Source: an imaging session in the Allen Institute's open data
# In a mouse that has not learned the task, visual cortex surges with the animal's own licks

A mouse faces a screen of motionless stripes. Every so often they turn by a right angle, and a prompt lick earns water. This mouse has not grasped the rule. It probes the spout about every four seconds, whatever the screen does.

Its primary visual cortex (V1) keeps time with that habit. Between movements the neurons sink into a lull, sometimes broken by a beat of about four cycles per second. Just before the tongue reaches the spout they rise together, about as high as they do for a new image. Under these swings the cells hold an accurate, unfading description of the stripes, and they register nearly every change that the mouse lets pass.

## The circuit and the experiment

V1 receives the retinal image through the thalamus, mainly in layer 4. Neurons in layers 2 and 3 combine that input with local and long-range signals and send the result to other cortical areas. Above them, layer 1 holds a sparse population of inhibitory cells among incoming axons.

This session followed 1,716 cell bodies for an hour in one 15-week-old male, head-fixed on a running wheel. A two-photon microscope scanned eight stacked planes from 40 to 315 µm deep, each 9.5 times a second. The planes run from layer 1 to roughly the top of layer 4. The calcium indicator, jGCaMP8s, was concentrated in cell bodies and expressed in excitatory and inhibitory neurons alike, so cell types cannot be told apart. Activity is given as a percentage of baseline fluorescence (ΔF/F). Very few cells appeared twice: only six overlapping pairs in neighbouring planes had closely matching activity.

The task was the first stage of change-detection training in which water must be earned (Groblewski et al., 2020). Four static gratings were used, two vertical and two horizontal. By the standard protocol, the members of each pair have their black and white stripes swapped. Orientation changed 246 times, with no blank between images. Early licks postponed the change, so one grating stayed up for 7 to 63 seconds.

The mouse licked in time after 31% of test changes ("hits") and after 30% of 40 sham changes. Its licking rhythm alone predicts about 26%, so any real detection was slight. It walked or ran slowly for 18% of the hour. All measurements below come from this one session. Findings from other work are cited, and mechanisms are proposals.

## Most of the population rises ahead of a lick

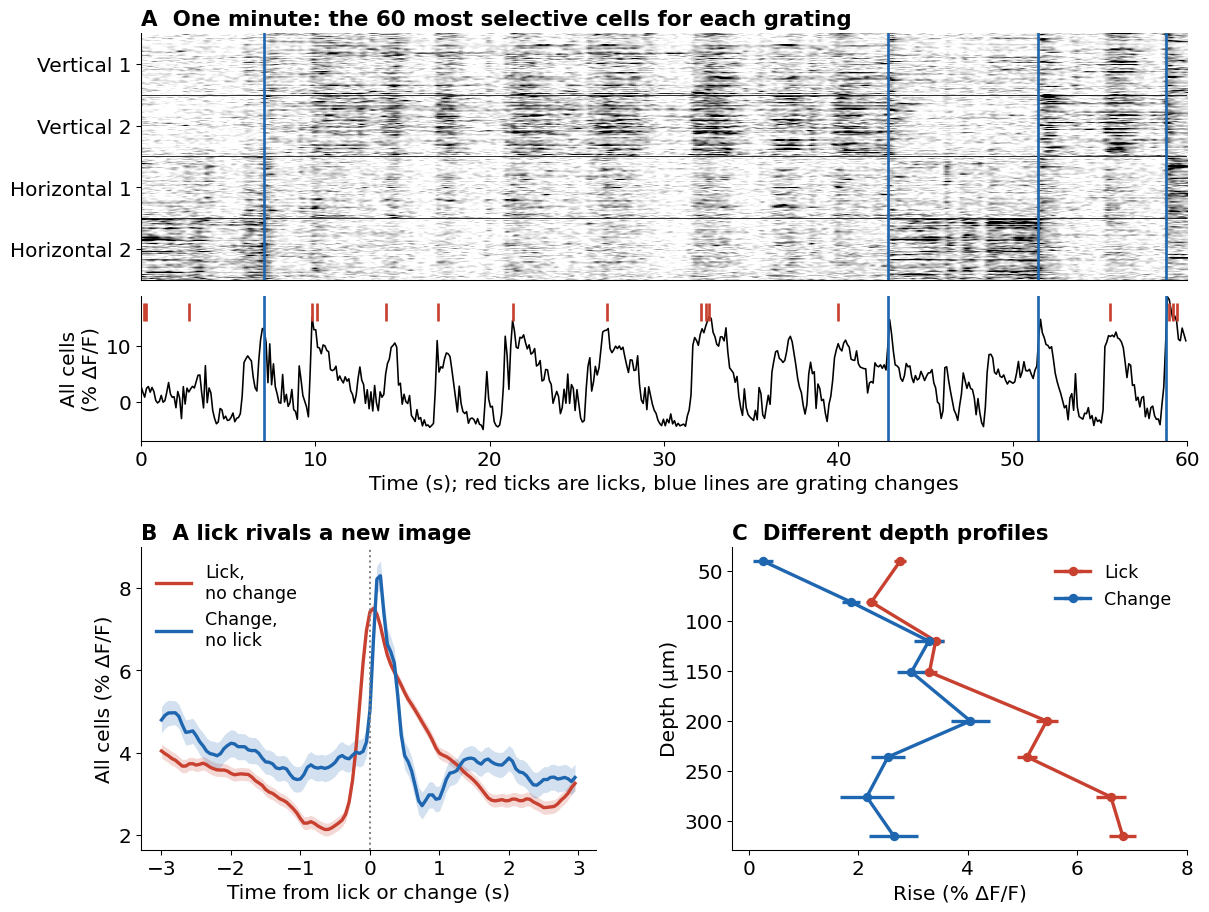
Panel A shows a particularly clear minute. One vertical grating stays on the screen for 36 seconds, yet the cells that prefer it swell and subside again and again, in step with the licks.

Across 565 lick bouts well away from any change, most of them a single lick, the average cell rose from 2.4% to 6.9% (panel B). A change with no lick took it to 6.6% from a higher starting point, with a briefer and slightly taller peak. The surge was halfway up 0.09 to 0.16 seconds before tongue contact, depending on the plane, so touching the spout cannot have started it.

The surge was also the more widespread event. It reliably raised 95% of cells, against under 1% at arbitrary times, and lowered almost none. With equal numbers of events, licks raised 79% of cells and changes 45%. Some of this breadth is glow from the surrounding tissue, the neuropil. With that glow subtracted at full strength, the 95% falls to 67%, and the matched figures to 48% and 28%. Displacement of the brain is an unlikely cause, since it should dim many cells while brightening others.

The tongue is not essential. Small wheel movements without a lick raised the population by 3.9 percentage points and favoured the same cells (correlation 0.82). Licks with almost no wheel movement raised it by 5.2 points. The starting state mattered far more: a lick from stillness added 6.3 points, and a lick during running only 1.0.

The surge therefore looks like a passage from a quiet cortical state to an active one, which running has already accomplished. Movement is known to drive widespread activity in mouse cortex (Stringer et al., 2019; Musall et al., 2019). This novice moves in short, separate bouts, so its V1 makes the passage hundreds of times an hour. A shared input from the thalamus or from arousal systems could produce it.

## Licks and changes weight different cells and depths

A cell's rise at licks said nothing about its average rise at changes. The correlation across cells was −0.04, although each measure repeated well on its own (0.89 and 0.83).

The two signals also divided the depth of cortex differently (panel C). The 51 cells at 40 µm, presumably layer 1 interneurons, rose by 2.8 points at licks and only 0.3 at changes. At 120 to 151 µm the two events were about equally effective, at roughly 3 points each. The change response peaked at 200 µm. The lick surge kept growing, to almost 7 points at 276 and 315 µm, and this deep bias survived full neuropil subtraction. Over half a second the deep surge was nearly three times the average change response, though less than twice as tall at its peak. The arrival of a deep cell's best grating raised it about as much as a lick did.

One guess is that movement enters by two routes. Long-range axons could excite layer 1 directly, while a rise in thalamic drive lifts the cells nearest layer 4. Against a simple relay from below, the deepest planes did not rise first. The planes at 200 and 236 µm were as early as any, though the differences approach the limit of the recording's timing.

## A motionless image does not fade, and licks amplify it

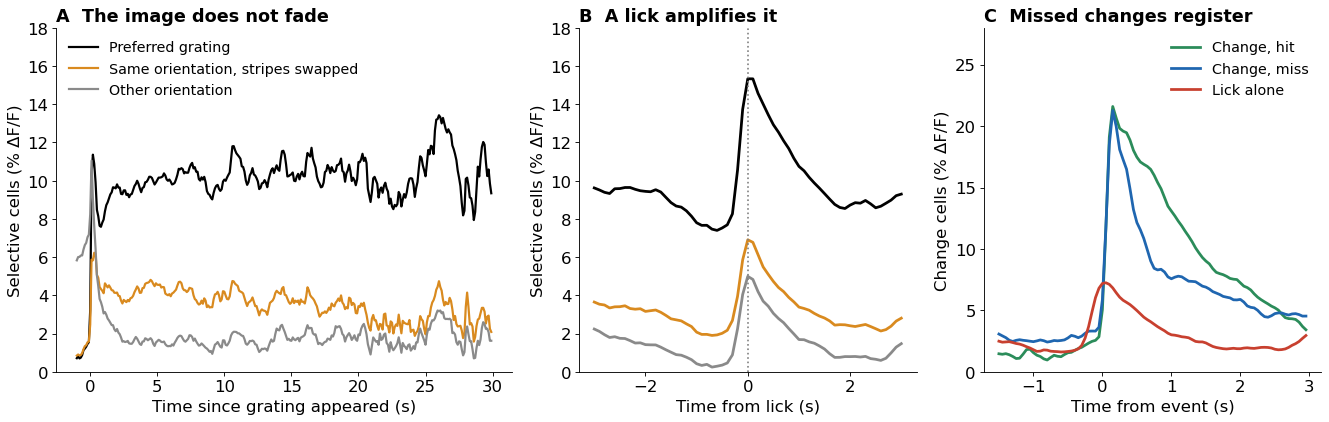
Sensory neurons usually adapt to a constant stimulus. These cells did so only briefly. In grating-selective cells, firing inferred from the calcium signal peaked at about three times its later level, then settled within a second onto a plateau. In the 29 presentations lasting over 25 seconds, cells preferring the displayed grating stood at 10.3% between 2 and 7 seconds and at 10.2% between 20 and 25 seconds. Panel A shows the plateau, with preferences established on separate trials. Cells preferring the other orientation start high because their stripes have only just vanished.

Sustained activity differed among the four gratings in 87% of cells, against 1% with shuffled labels and 82% after full neuropil subtraction. Most preferences were modest: the grating explained a median 15% of a cell's variation between presentations. About two thirds of selective cells also distinguished their favourite grating from its stripe-swapped twin. They reported where the light and dark bars fell, as classical simple cells do.

Together the cells were almost unambiguous. From two seconds after a change, a tenth of a second of activity identified the orientation 99.8% of the time on held-out trials, and the exact grating 95% of the time. Even in the deepest twentieth of the lulls, orientation was 97% correct.

The lick surge strengthened this description (panel B). Cells preferring the displayed grating gained 6.8 points, while cells preferring the other orientation gained 3.9. The gap between them widened by 40% from the preceding lull, with or without extra neuropil subtraction. The surge thus combines a general lift with an amplification of whatever is on the screen.

The long presentations were long because the mouse kept licking, but the image also survived its pauses. The gap between the two groups of cells averaged 8.3 points overall and sagged to about 6 between one and three seconds after a movement. In the 45 presentations where the mouse went more than five seconds without licking or moving the wheel, it was back at 7.4. No pause lasted beyond about 16 seconds, and the eyes and face may still have moved.

Each movement might raise the gain of the visual pathway, or it might jog the eye and refresh the retinal image. In monkeys, movement-related activity in visual cortex largely disappears once retinal input is accounted for (Talluri et al., 2023). Here the surge was larger with vertical than with horizontal stripes, 5.3 against 3.8 points, as sideways eye movements would predict. But vertical stripes also had deeper lulls, and from equal starting levels the difference was only 0.7 points. Amplification occurred with both orientations, and the cells most sensitive to a new image, described next, gave only an ordinary response to licks. A change of state fits best, though the retina may contribute.

## The cortex registers the changes that the mouse misses

About 10% of cells responded to the arrival of all four gratings. The clearest of these change cells, 4 to 5% of the population, rose on separate trials by about 16 points at a change and by only 5 at a lick. They reached nearly the same peak on hits and misses (panel C above). Their response was somewhat larger on hits when averaged over the first third of a second, 17 against 15 points, and it lasted longer. Licking and reward could account for that difference.

Within a quarter of a second, the population as a whole signalled 99% of hit changes and 98% of missed ones on held-out trials. It gave a false signal at under 1% of unchanged moments, including moments of licking.

The opening burst was also more than a louder version of the plateau. The pattern of orientation preferences across cells repeated well within the burst (correlation 0.83) and within the plateau (0.91), but only weakly between them (0.37). The burst partly answers the loss of the old grating, whose stripe position it carried about 70% as strongly as that of the new one. Brief and sustained thalamic inputs, followed by local inhibition, could also favour different cells in the two periods.

Activity before the change did predict the outcome, in an unexpected direction. The mouse scored on 42% of trials when V1 had been in its quietest third, and on 19% when it had been in its most active third. This need not mean that a quiet cortex sees better. Lulls also foretold licks when nothing changed, 31% against 17%, and the relation nearly vanished among trials with a still wheel. A lull mostly marks a pause that the next lick is about to end.

The failure at this stage therefore seems to lie in the use of the visual signal. Learning presumably has to link an already reliable pattern in V1 to the decision to lick. Total activity would be a poor guide for a downstream area, because the mouse's own movements imitate it.

## In the pauses, cells beat together near four hertz

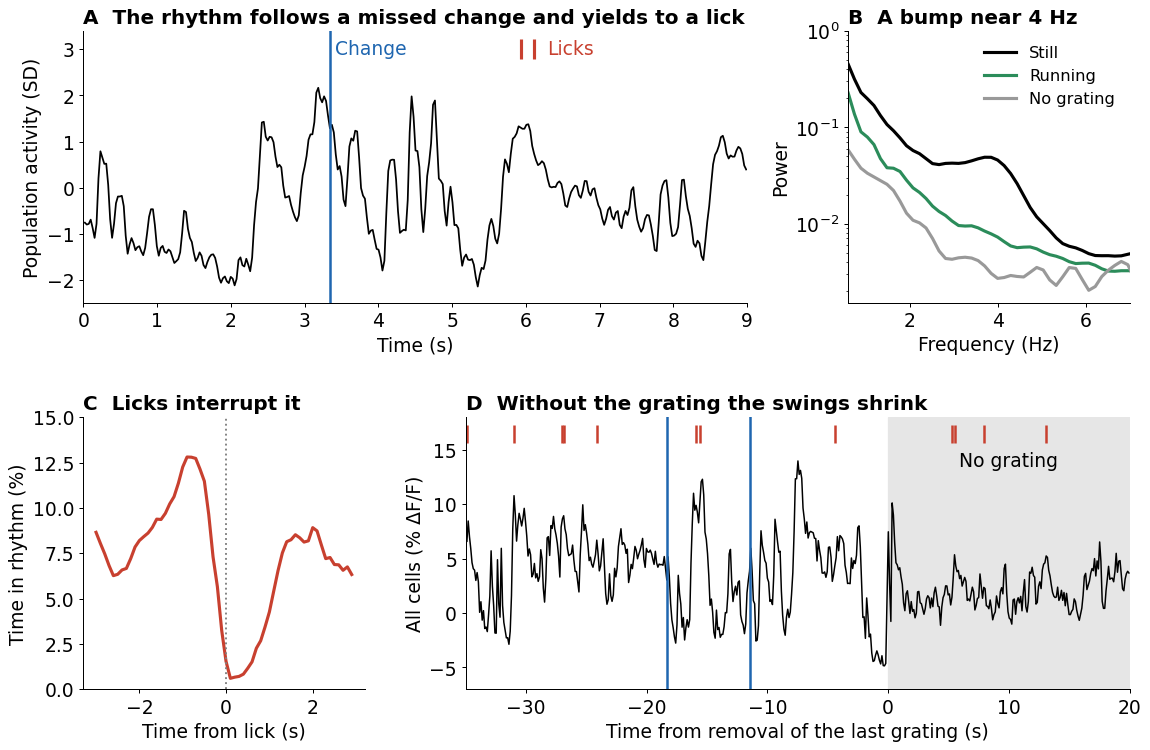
During stillness the population often broke into a rhythm of about 3.8 cycles per second, resolved by combining planes scanned in turn (panels A and B). There were 320 strong bursts, typically 0.7 seconds long and at most 3.3. They filled 16% of still time and under 0.1% of running time.

Licks interrupted them. Bursts occupied 12% of the time shortly before a lick and 1.4% shortly after (panel C). A missed change encouraged them, doubling their share from 8% beforehand to 17% in the following couple of seconds. After a hit their share was under 1%. The rhythm did not explain the misses, because it was no more common before misses than before hits.

During bursts, 96% of cells moved in phase with the other planes and none reliably moved against them. After full neuropil subtraction, 62% remained in phase. The beat was about four times larger at 315 µm than in layer 1, and about 30% larger in a cell when its preferred grating was showing. The common sign and the dependence on the image argue against tissue motion from breathing.

This closely resembles the 3 to 5 Hz rhythm known from electrical recordings in awake mouse V1. That rhythm can be evoked by visual stimuli, reduces responsiveness (Einstein et al., 2017), and has been tied to the loop between thalamus and cortex (Nestvogel and McCormick, 2022). Probably the thalamus slips into rhythmic bursting when movement stops, and the next movement returns it to steady firing. The growth with depth fits that account, but the thalamus was not recorded.

## Without the grating the swings shrink, and a few cells are released

The recording includes about 20 seconds without a grating at each end of the session, when the screen was presumably blank. These samples are short, but they agree. Population activity fluctuated with a standard deviation of 1.6 points in each. Equally long stretches with a grating had a median of 3.9, and none was as steady. The four-hertz beat was absent (panel B above).

The opening period could simply reflect an alert animal at the start of a session. At the end, however, the swings shrank as soon as the grating vanished, while the mouse went on licking (panel D). Its three lick bouts there raised activity by only 0.4 to 2.3 points, although about three in ten bouts under a grating did as little.

Visual drive may therefore enlarge the "internal" fluctuations. That would fit the finding that running affects excitatory V1 cells much less in darkness than during stimulation (Pakan et al., 2016), although movement is also known to drive V1 without any stimulus (Stringer et al., 2019).

A small group preferred the empty screen. Thirty-four cells, 2% of the total, were unusually active in both periods. Random pairs of grating stretches gave 0.2% on average and matched this count about once in a hundred. The cells so chosen averaged 26% and 30% in the two periods, and 5% under gratings. They occurred at every depth, including four of the 51 layer 1 cells, and they still joined the lick surge. Inhibitory neurons expressing the peptide VIP are known to be activated by movement and suppressed by high contrast (Millman et al., 2020). They are candidates, but these cells' identity is unknown.

## Orientation preference holds, while vertical stripes trade places

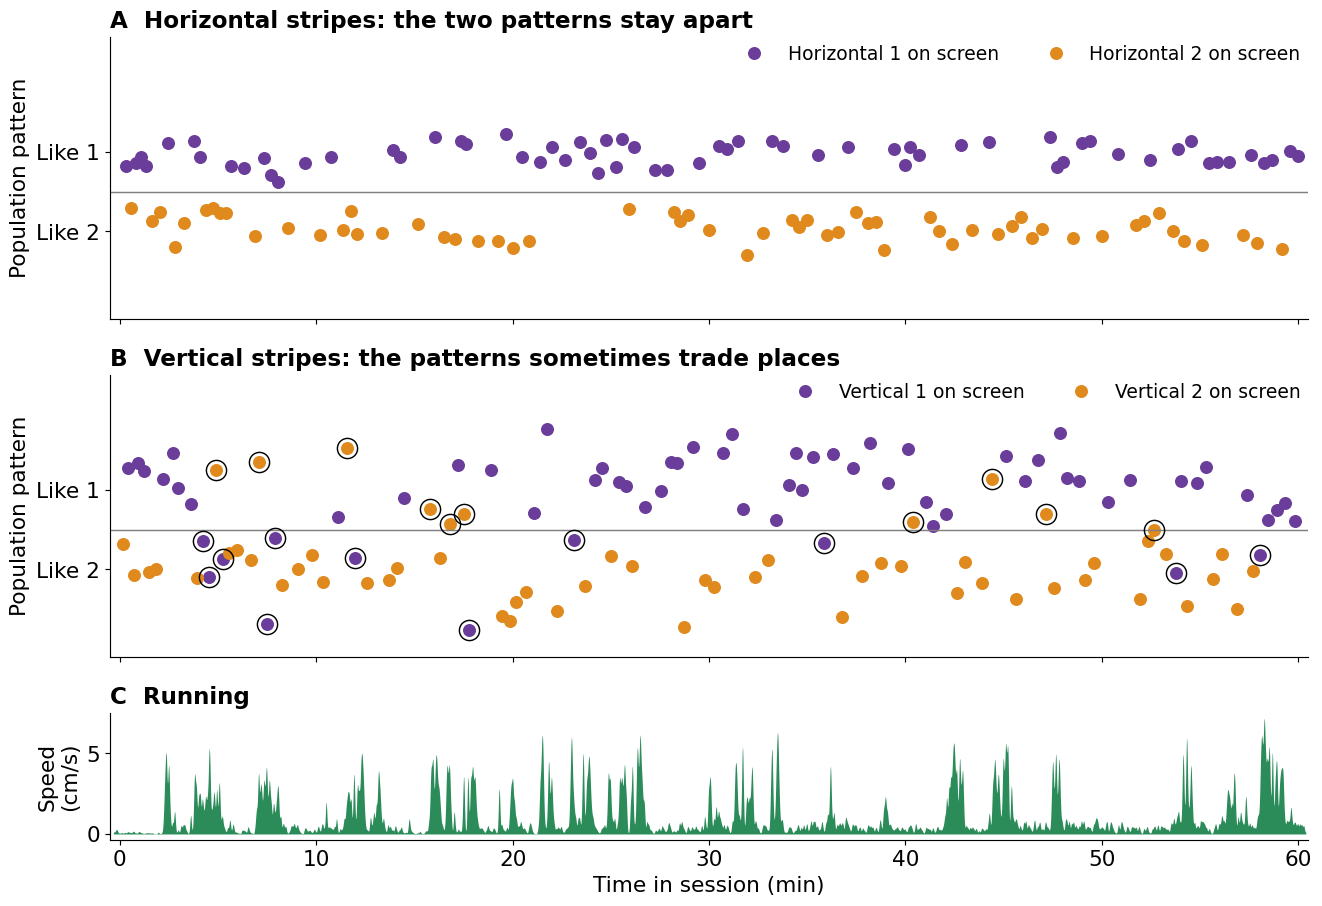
Of 761 cells that were selective in the first third of the session, 93% preferred the same orientation in the last third. Interleaved sets of trials agreed only slightly better, at 95 to 97%.

Preference for stripe position behaved differently for the two orientations. Among cells that distinguished the two horizontal gratings, 96% kept their preference. Among those that distinguished the two vertical gratings, only 66% did, where chance is 50%.

The vertical pattern reversed in episodes and then came back. In the figure, each dot is one presentation, placed by its resemblance to the usual patterns from other parts of the session. Circles mark those that resembled the wrong twin. This happened in 21 of 123 vertical presentations and in none of 123 horizontal ones. It happened in 14 of 36 vertical presentations with running, against 7 of 87 without. The swap was partial, since the best weighting of the cells still identified the true grating in about two thirds of reversals. The population reported the correct orientation in all 246 presentations.

The likely cause is gaze. Head-fixed mice move their eyes mainly sideways, often by 10 to 20 degrees (Meyer et al., 2020). A sideways shift can put a white vertical bar where a black one was, while leaving horizontal bars much the same. Cells with perfectly fixed receptive fields would then appear to exchange preferences. Bleaching or a drifting focal plane should not single out one orientation and then undo itself.

Eye position was not available, so this remains an inference. Running is also not the whole explanation, since 13 of the 21 reversals fell in the first 20 minutes although the mouse ran about as much later. Still, much of what looks like unstable tuning in this session may come from stable cells viewing the screen through a moving eye.

